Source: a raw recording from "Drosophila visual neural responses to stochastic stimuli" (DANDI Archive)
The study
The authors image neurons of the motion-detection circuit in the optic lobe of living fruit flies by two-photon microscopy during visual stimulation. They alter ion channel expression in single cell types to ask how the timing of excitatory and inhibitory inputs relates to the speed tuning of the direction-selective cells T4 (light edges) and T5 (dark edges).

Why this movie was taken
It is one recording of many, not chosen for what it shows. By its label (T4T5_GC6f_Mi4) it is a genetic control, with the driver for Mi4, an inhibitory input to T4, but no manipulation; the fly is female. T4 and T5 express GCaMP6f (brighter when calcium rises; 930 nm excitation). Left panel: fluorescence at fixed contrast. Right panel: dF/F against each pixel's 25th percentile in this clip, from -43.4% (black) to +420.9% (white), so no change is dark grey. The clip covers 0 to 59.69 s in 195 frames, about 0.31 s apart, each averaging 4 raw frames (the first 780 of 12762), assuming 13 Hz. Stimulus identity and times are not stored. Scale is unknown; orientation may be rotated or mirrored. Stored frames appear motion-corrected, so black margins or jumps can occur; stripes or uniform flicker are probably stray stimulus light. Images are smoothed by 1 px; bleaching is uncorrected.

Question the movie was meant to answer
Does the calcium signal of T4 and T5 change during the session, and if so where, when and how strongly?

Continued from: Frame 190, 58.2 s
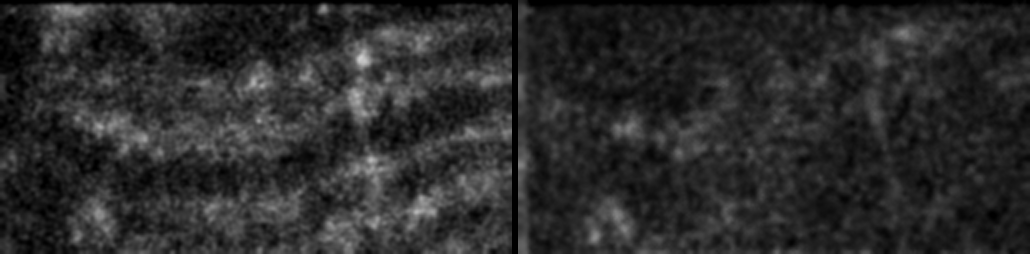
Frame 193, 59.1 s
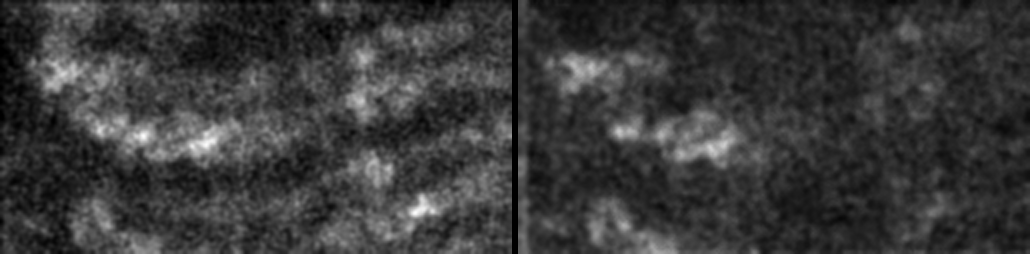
T4 and T5 terminals are now clearly building a strong response, and the order resembles the first one. The oval lower-band group, already active, is near its peak. In the curved band, the two modestly raised groups on the lower side keep their places as GCaMP6f builds: the inner one broadens through 58.8 s, and both climb sharply by 59.1 s. The marginal group rises from 58.5 s, first with a thin, edge-following streak; by 59.1 s the streak has gone and a compact cluster extends inward, in the place it occupied during both earlier strong responses. Calcium entry is therefore the likelier cause, though slight movement may contribute.

The gaps brighten throughout, for the third time together with these terminals. That recurrence supports light-driven activity, probably T4 responding to a light edge, over spontaneous firing or drift.

The oval group forms a ring at 58.5 s, perhaps terminals around an unlabelled neurite, and an adjacent patch joins later. Most far-band terminals change little beyond the uniform lift, favouring local drive. The fine process crossing the bands is hard to see from 58.5 s, so it may have been briefly active or briefly in focus.

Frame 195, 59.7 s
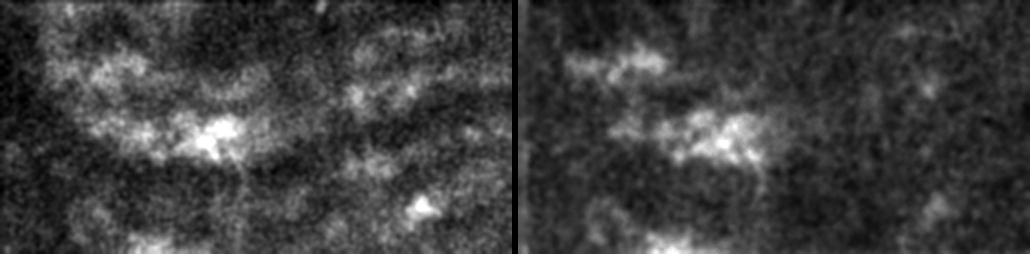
T4 and T5 activity is still building and shifting inward, away from the margin, as the clip ends. In the curved band, the inner cluster broadens and brightens through 59.4 s and holds several intense spots by 59.7 s, while the group nearer the margin weakens. The marginal group's peak also passes to its inner patch, and below, the oval group fades as its inner neighbour strengthens. These parallel handovers fit an edge crossing successive retinotopic positions, in the same order as at 9.8 to 11.4 s. The distant bright lower-band patch barely moves, so simple drift is unlikely.

A fine process again descends from the inner cluster, now also in raw fluorescence; its recurrence with strong activity renews the case for an active neurite, which I had weakened.

Across the clip, the lower side of the curved band, with the marginal group, responds three times as the stray light rises, and the upper side responds twice as it falls. Two terminal sets tied to brightening and dimming suggest mainly T4 and mainly T5 drive. The strong responses show no obvious fading, but this last peak and duration are not captured, and Mi4's contribution cannot be isolated here.

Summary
T4 and T5 compare signals from neighbouring points of the eye, so they respond selectively to moving light and dark edges. GCaMP6f reports calcium entering their processes, here probably lobula plate terminals. After a brief early rise and a small event at 6.8 s, five main responses followed, each during a slow change in field-wide stray light. As light rose from about 8 to 12 s, 33 to 37 s and from 57 s, the lower side of the curved band and the marginal group responded strongly (8.3 to 13.5 s; 33.2 to 38.2 s; from 57.5 s, still building at the end). As it fell from about 22 to 26 s and 47 to 50 s, terminals on the band's upper side responded instead (23.1 to 25.5 s, with a further peak at 26.5 s; 47.7 to 50 s). Light edges driving T4 and dark edges driving T5 would explain this. Weaker activity at 18.2 to 21.8 s, and isolated spots near 29, 42 and 45 s, had no such light change.

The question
Yes for this clip, though the stimulus must be inferred. Calcium changes clearly, locally and repeatedly. With stray light subtracted, the lower curved-band cluster rises by at least 360% at 11.4 s, when much of it is at the display limit, about 260% at 35.1 s and about 300% at 59.7 s while still rising; it is at rest at 45.8 s. The upper side reaches about 300% at 24.0 s and 255% at 48.0 s. Distant bands respond briefly and mostly weakly, except one upper-band group (about 220% at 20.3 s). The strong responses show no obvious fading, but this is about 60 s of a roughly 980 s session. Four recordings from other flies in the dataset show nearly the same light timing, with strong responses mainly in the same periods. A shared stimulus schedule is therefore likely. Its identity and direction, layer identity and Mi4's contribution cannot be judged.

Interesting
1. Rising and falling light recruit almost separate terminal sets: response patterns match closely within each kind (correlations 0.89 to 0.95 for rises, 0.85 for falls) but not between them (0.03 to 0.12). Confidence that two sets exist is high; that they are mainly T4 and T5 is moderate, since edges in different directions or positions could also separate them. Logged edges of both polarities, or imaging T4 and T5 separately, would test it.

2. Handovers run inward at 9.8 to 11.4 s, 24.0 to 25.2 s and 59.1 to 59.7 s, but toward the margin at 35.1 to 36.6 s and 48.0 to 49.5 s. A light and a dark edge sweeping one way, then a pair sweeping back, could explain this. Confidence in the order is moderate to high, in the cause low to moderate, because each terminal should prefer one direction yet the same sets respond both ways. Edges in known directions, with receptive-field mapping, would test it.

3. A two-lobed structure at the field's edge brightens around 11.4 and 22.2 s and from 27.4 to 31.7 s, without fixed timing relative to the terminals. The bright body at 36.6 s is elsewhere, at the marginal terminal group. The edge structure might be an independently active varicosity or neurite bundle, or tissue entering focus. Confidence that this is calcium activity is low. Fast volumetric imaging with a red structural label would distinguish these.

